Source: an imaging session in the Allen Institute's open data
# Over an hour of pictures, VIP cells respond more and more to a blank screen

A mouse ran in front of a grey screen for five minutes, and the VIP interneurons in its primary visual cortex did little. It then watched an hour of flashing photographs, without reward. When the grey screen came back, the same cells were on average three times as far above their resting level, and they stayed there for the whole five minutes.

A similar change had been developing throughout the hour, visible whenever a flash was skipped. The cells' response to such a gap grew five- to eightfold, while the minority of cells that the pictures excited lost most of that response within minutes. Other work describes two modes of VIP activity, one for new pictures and one for familiar ones. This population moved from near the first mode to the second in a single sitting.

## The cells and the experiment

VIP cells are inhibitory neurons named for vasoactive intestinal peptide. They inhibit somatostatin interneurons, which inhibit the excitatory pyramidal cells, so VIP activity tends to raise the gain of the local circuit. Somatostatin cells inhibit VIP cells in return. VIP cells are known to be active during running and suppressed by high-contrast patterns (Millman et al., 2020, PMC7591255).

In mice trained to detect changes in a stream of pictures, novel pictures excite VIP cells. Familiar pictures suppress them, and the cells then ramp up between flashes and during omitted ones (Garrett et al., 2020, PMC7043888). That study left open whether the switch needs reward or can follow from passive exposure.

This Allen Institute session followed 36 VIP cells, 175 µm deep in layer 2/3, in a 142-day-old female. About a third were dim, and some of those may be dendrites rather than cell bodies. The mouse had learned the change-detection task with one set of pictures. The eight shown here came from a second set, which she had seen in only three earlier sessions. On this day she just watched. A picture appeared for 0.25 s every 0.75 s and repeated, typically 12 times, before another replaced it. There were 354 such changes and 172 omitted flashes. Grey periods came before and after, and ten showings of a 30-second film ended the session.

The mouse ran for 99% of the session, averaging 33 cm/s. The usual contrast between rest and running was therefore absent, and during the flashes VIP activity was unrelated to speed (correlation 0.03). Activity below means calcium fluorescence as a percentage above each cell's resting level, averaged over cells unless stated otherwise. That level includes background signal, so the percentages understate the true changes.

## The same grey screen, an hour apart

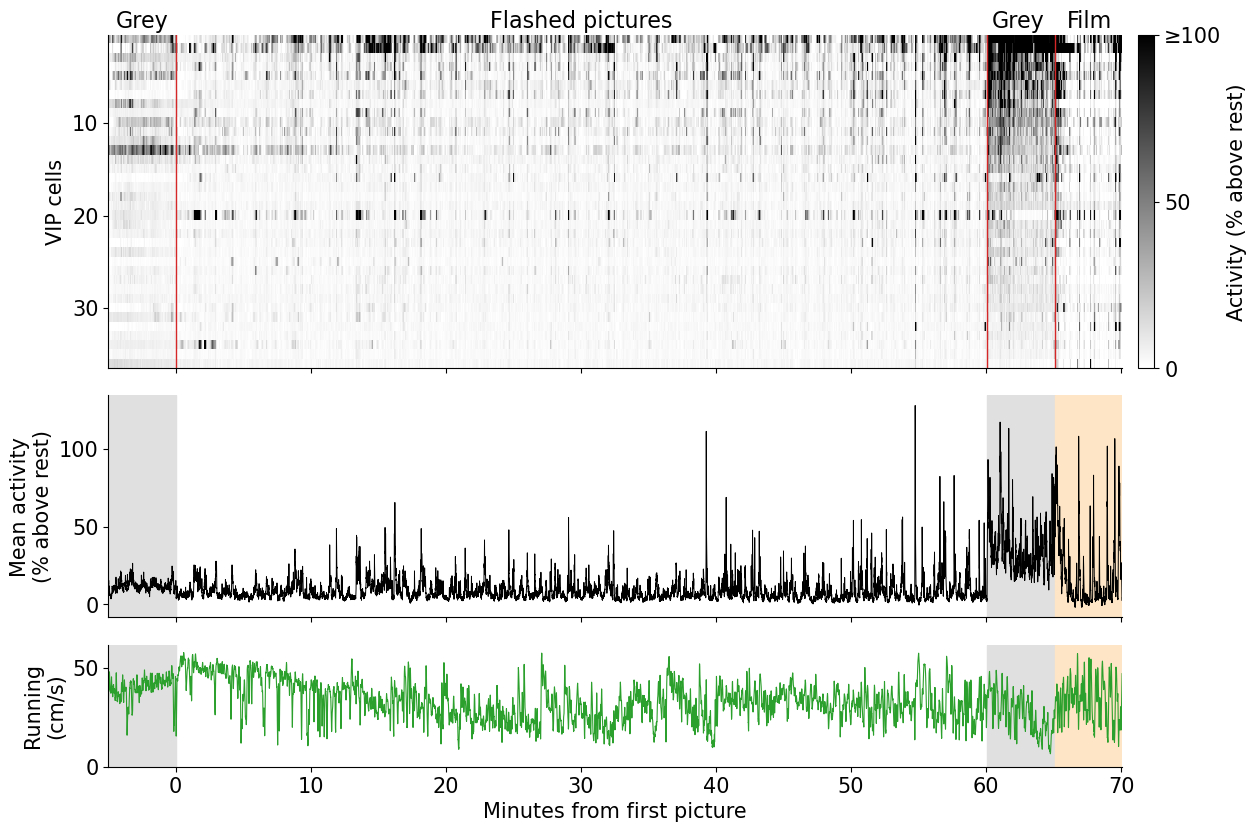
The population averaged 11% above rest on the first grey screen and 35% on the second. The most active cells lift these means, but the median cell also rose, from 7% to 17%. Thirty of the 36 cells were higher the second time, and the six exceptions had all dimmed over the hour, a slow drift that is removed in the top panel. Firing inferred from the calcium signal was about ten times greater.

While the pictures continued, little of this showed in the average. During the last five minutes of flashes the population stood at only 10%. About a second after the final flash it began to climb, and within five seconds it reached about 90%. It then settled on a restless plateau and still averaged 33% in the fifth minute.

Such an abrupt step cannot be a slow drift of focus. Nor does running or pupil-linked arousal account for it. The mouse was slower on the second grey screen (27 against 40 cm/s), with a slightly smaller pupil, and both would ordinarily predict less VIP activity. At moments of matched speed and pupil size, the two periods gave 11% and 37%.

The likeliest reading is that the cells had become more excitable, or were receiving more background excitation, and that each flash held them down. Ending the flashes would then expose the new state. Five minutes of raised activity is hard to explain as surprise at one missing picture. There was no comparison hour without pictures, however, so the cause could be the pictures or simply an hour of running under the microscope.

## The omission ramp grows through the hour

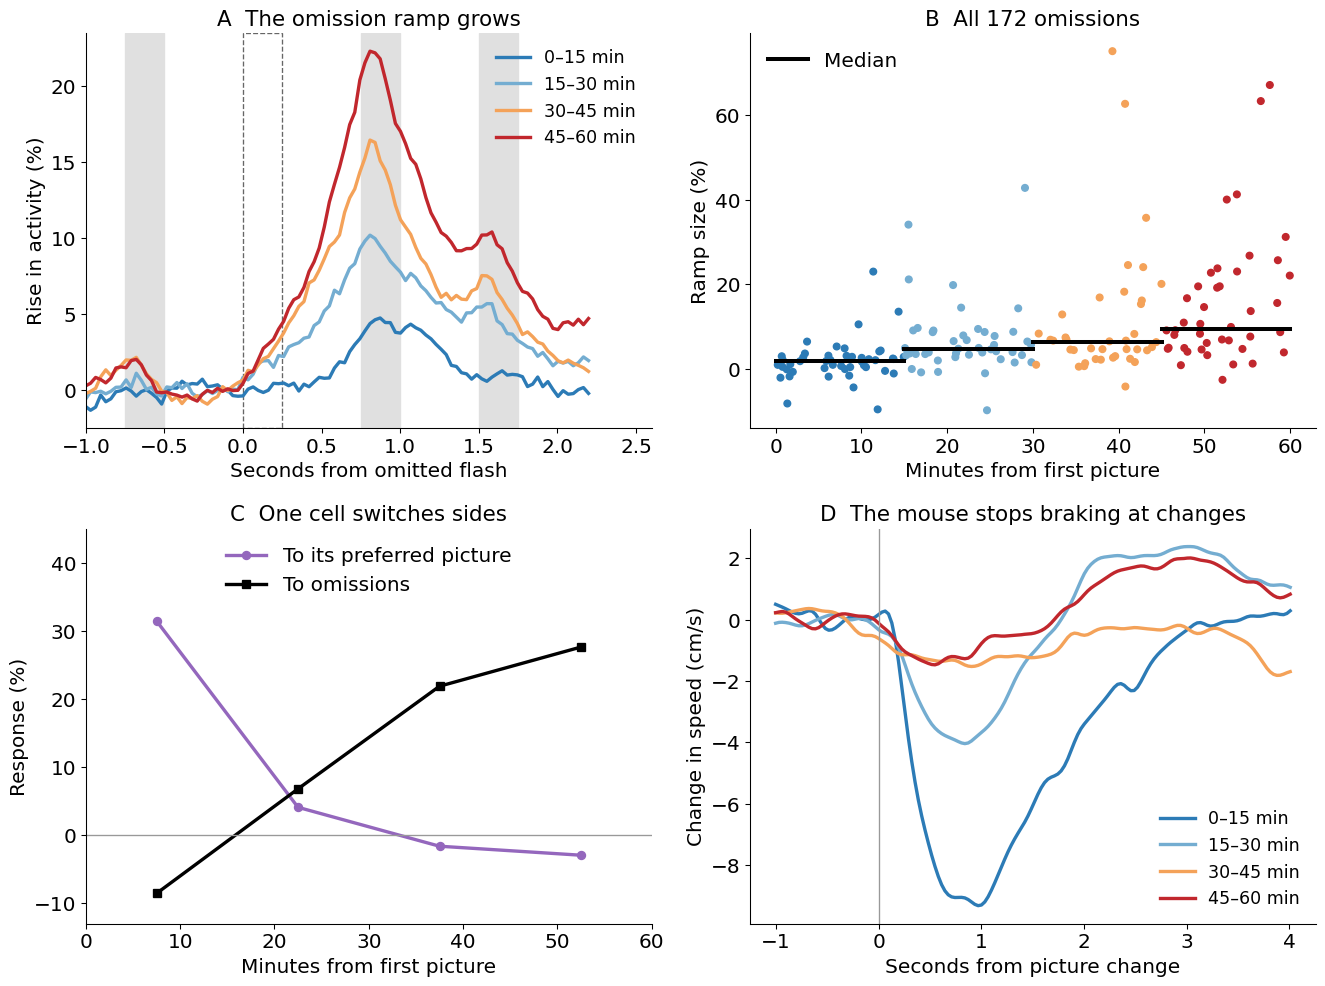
Skipping a flash stretches the grey gap from 0.5 to 1.25 s. Thirty-two of the 36 cells ramped up in that gap, as expected for VIP cells. The unexpected part was how much the ramp depended on time (panels A and B; grey bars are flashes and the dashed box is the omitted one). Just before the next picture, it averaged 2.0% in the first quarter of an hour, then 7.0%, 11.2% and 15.3%. A few very large ramps lift these means, but the median also rose, from 1.9% to 9.6%. The ramp grew significantly in 31 cells and shrank in none.

The small ramp in ordinary half-second gaps developed early. In the first five minutes, inferred firing was about five times higher during and just after a flash than just before it. The balance had reversed by the end of the first quarter, and from then on firing was about three times higher just before a flash.

During omissions the cells rose together. The 23 with the largest ramps reached half height between 0.41 and 0.62 s after the flash was due, and half of them did so between 0.50 and 0.53 s. Their order did not repeat from one half of the omissions to the other, so there was no sign of a sequence counting out the interval. The returning picture cut inferred firing by about 80% within roughly 0.1 s. A slow shared rise and a fast stop suggest a common excitatory drive interrupted by visually evoked inhibition, plausibly from somatostatin cells.

The growth appeared both in cells whose resting fluorescence brightened over the hour and in those that dimmed. It remained when all the surrounding tissue's glow was discounted (1.3% to 12.3%, significant in 22 cells), and for omissions far from any eye movement. Speed and pupil size did fall after the first quarter. They then stayed nearly level while the ramp doubled again.

One rival does survive. Early on, the mouse braked by 8.8 cm/s after a picture change, probably a habit from sessions in which changes brought water. That response shrank to 3.6, 1.3 and finally 1.0 cm/s (panel D). She was ceasing to react to the pictures while her VIP cells changed. Growing familiarity, slow sensory adaptation and loss of interest all fit these data.

## Excitation by the pictures fades within minutes

About ten cells were excited by a picture in the first quarter, against at most three in any later quarter. The two strongest preferred different pictures and averaged about 32% and 17% per flash, while the others gave 3–10%. In the second quarter those two had fallen to 4% and 2%, and they did not recover. Both had already lost about 85% of their response after the first five minutes. Much of the early activity came in a handful of intense episodes, in which the response accumulated flash upon flash.

The strongest cell changed sides (panel C). At first it was excited by its picture, most of all just after each flash ended, and it had no omission ramp. Its 9% fall during omissions was mostly the decay of those picture responses. By the last quarter it dipped by 3% after that same picture and rose during omissions, by 28% on average (median 8%). It had not faded from view, since it still produced transients of 350% late in the session. The second strongest cell gained almost no ramp.

A single VIP cell can thus resemble both published modes within an hour, without reward. A plausible mechanism is that excitation from picture-selective pyramidal cells weakens with exposure, letting the inhibition evoked by the same picture win. This is only a partial answer to the question about passive exposure. The pictures were already in their fourth session, so the hour may have reinstated something learned earlier. The two changes also ran on different clocks: the ramp kept growing long after the picture responses had faded, and it grew from 3% to 15% in the other 26 cells.

## Four pictures let activity build, and a change knocks it back

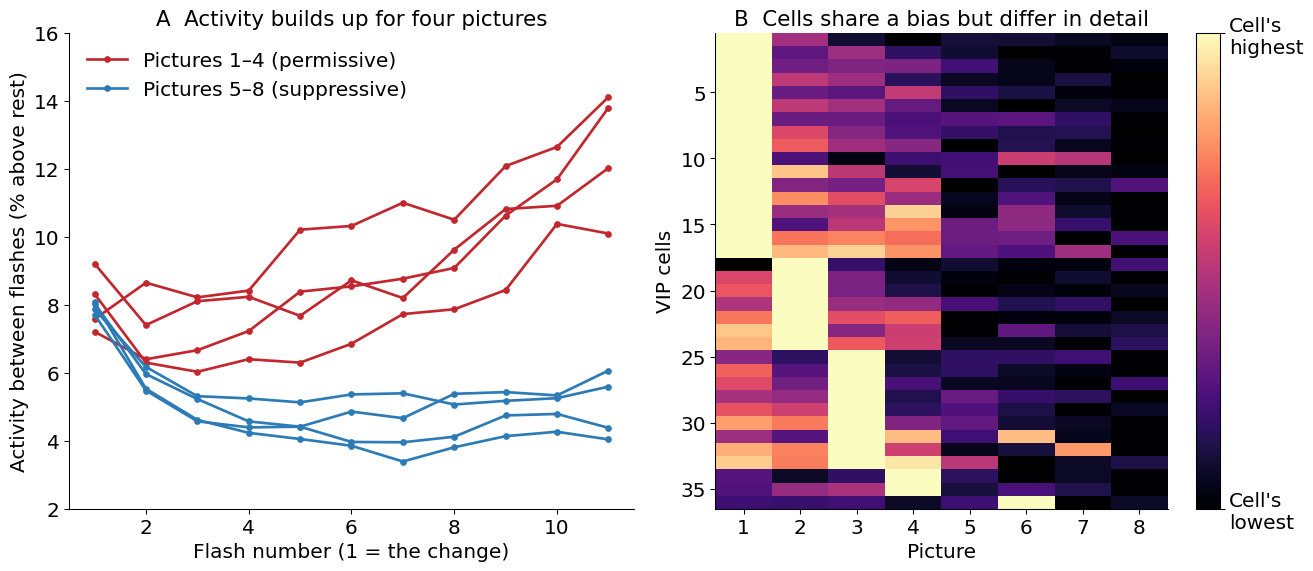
The eight pictures were matched in mean luminance, but the cells treated them as two groups. Between flashes of four "permissive" pictures the population averaged 10% above rest. Between flashes of four "suppressive" pictures it averaged 5%. The same split appeared in two separate halves of the data, and running speed did not differ reliably among pictures.

The difference widened with repetition (panel A). For permissive pictures, activity climbed from 7.6% at the third to fifth flash to 11.3% at the ninth to eleventh, rising in three quarters of 140 runs of repeats. Inferred firing more than doubled, so the climb was more than lingering calcium. For suppressive pictures, activity barely moved, from 4.7% to 5.0%, although inferred firing doubled here too, from a level about ten times lower.

A change of picture undid the build-up. Over the next two seconds the population fell from 8.9% to 6.3%, with significant falls in 32 cells and rises in none. Even a change from one permissive picture to another lowered activity, from 12.6% to 9.1%, whereas continued repetition raised it further. Only changes from a suppressive to a permissive picture left it level. Braking was not the cause, because the fall was at least as large on the 95 changes at which the mouse did not slow.

Inhibition that tires with repetition would explain this. Each picture would recruit its own inhibitory pathway, which weakens over several seconds, and a new picture would recruit a fresh one. In other mice, somatostatin responses to a sustained high-contrast stimulus mostly declined over seconds while VIP responses grew (Heintz et al., 2022, PMC8873261). The cells might instead be anticipating the next change, which never came before ten flashes had passed. The small rise in firing under suppressive pictures fits either idea, with strong suppression hiding most of the build-up.

## The gaps carry the picture's identity

Although only a minority of cells were clearly excited by a flash, all 36 had a level of activity between flashes that depended on the picture (32 with the surrounding glow discounted). They shared a strong bias: 35 were most active with one of the four permissive pictures. Within that bias they differed (panel B), and their profiles were similar in the two halves of the hour (median correlation 0.80).

Those differences were informative. Activity in the grey gaps, averaged over a run of repeats, identified the picture in 68% of 350 held-out runs, against 12.5% by chance. The population's overall level alone gave 22%, and running and pupil together gave 16%. Some of this may be calcium left over from the flash, since the much sparser inferred firing in the gaps gave about 35%. Neighbouring cells had slightly more similar profiles than distant ones, as expected if they draw on overlapping local circuits. Each picture probably sets a balance of excitation and inhibition that differs from cell to cell.

The omission ramp shared the population's bias, being about twice as large after permissive pictures (11.3% against 5.8%). The picture's signature also outlasted a skipped flash. Activity at the end of a single omission identified the picture about a third of the time, as did activity in a single ordinary gap. The pattern of the added rise alone was near chance in both cases, so it remains open whether the ramp has a separate, less selective source.

## During the film, bursts follow saccades in one direction

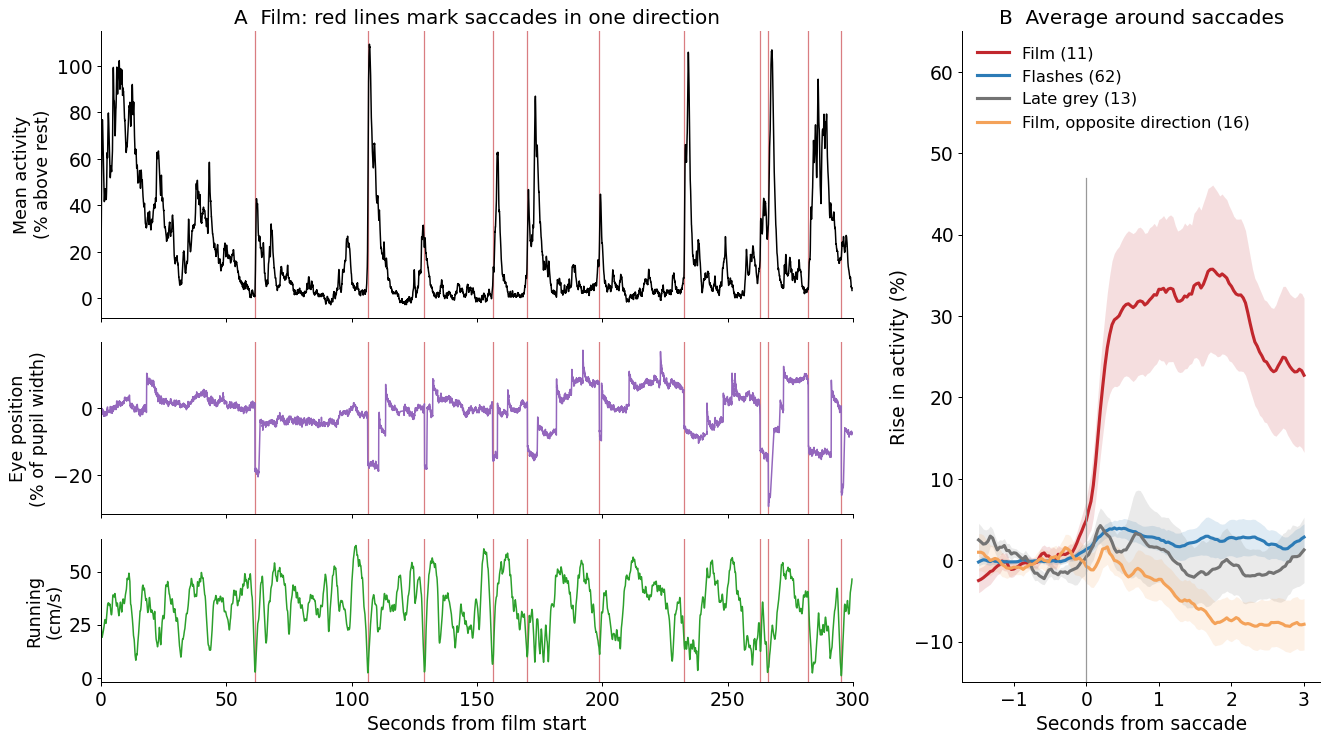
The film did not suppress the cells at first. They averaged 55% during its first showing, above even their grey-screen level, then 22% in the second and 9% in the third. Later showings ranged from 5% to 27%, lifted by bursts. Like the pictures, the film may excite VIP cells at first and lose that power with repetition. Its onset also came with a wider pupil and a doubling of running speed, so arousal may have contributed to the early peak.

After the first minute the population lay near rest, interrupted by nine bursts, several of which doubled its fluorescence. These came at different points in the film. Eight of the nine peaked within four seconds after a saccade, a rapid eye movement, in one particular horizontal direction. Those windows covered only 18% of the time.

The 11 saccades in that direction were followed by an average rise of 33%, steepest in the first 0.3 s, and all 36 cells rose on average. The same moments of the film in other showings produced no rise (−2%). Neither did 16 somewhat smaller saccades in the opposite direction (−4%). The image of the brain barely shifted, and the rise was still 28% with the surrounding glow discounted.

The effective saccades came at the bottom of a sharp brake, from about 37 to 11 cm/s, which usually began more than a second earlier. VIP cells, known for their activity during running, here burst just as the mouse nearly stopped and set off again. Braking seemed insufficient by itself: nine near-stops without such a saccade gave 1%, while eight with one gave 28%, although those eight were also deeper stops.

The saccade was not sufficient either. Movements in the same direction gave 3% during the flashes (62 saccades) and nothing on the late grey screen (13). One striking exception came 55 minutes into the flashes, when a stop and a saccade preceded the largest burst of the session, about 130%.

Mouse visual cortex is known to receive a direction-specific saccade signal from the pulvinar, a thalamic nucleus, and to combine it with visual input (Miura and Scanziani, 2022, PMC9534749). That signal could contribute here, but it also occurs on a grey screen, where these cells did not respond. A simpler guess is that the shifted gaze placed a different part of the scene over these cells' receptive fields, changing their visual input for seconds. A surge of arousal as the mouse sets off again is also possible. The events are few, and the link was found by inspecting the bursts, so it needs confirming in other mice.

## The quiet cells are not silent

Four cells lacked a reliable omission ramp, but none of them was silent. One was the picture-driven cell that lost most of its response and gained little in its place. Another made no large transient, meaning one above 50%, for more than an hour, and then made four during the film, reaching about 200%. A fifth cell, with a barely detectable ramp, likewise made nearly all of its large transients during the film. It was among the four cells that followed the film most faithfully, with correlations between showings of 0.5 to 0.6, against a median of 0.09.

The remaining two came closest to responding to nothing shown. They neither ramped nor followed the film, and they had at most a modest dependence on picture identity. Yet they produced about 15 and 60 large transients, the biggest exceeding 300% and 450%. These typically fell in the population's most active 1–3% of moments, as did the large transients of many other cells. Such cells may receive the same shared drive as their neighbours but have a higher threshold, or their weaker firing may go undetected.

## What this suggests about the circuit

In this one mouse, VIP activity changed on three timescales. Over seconds, repetition of certain pictures let it rise, and a change pushed it back. Over minutes, picture-evoked excitation faded. Over an hour, activity during blanks grew, eventually lasting minutes when the pictures stopped. All this happened in an animal that hardly stopped running.

If these cells disinhibit pyramidal neurons as they do in other experiments, the cortex late in the session was raising its gain whenever its accustomed input went away. That is an inference, since no other cell type was recorded and nothing was manipulated. The direct lesson is that a session average would misdescribe these cells: their omission response was 2% or 15%, depending on when it was measured.

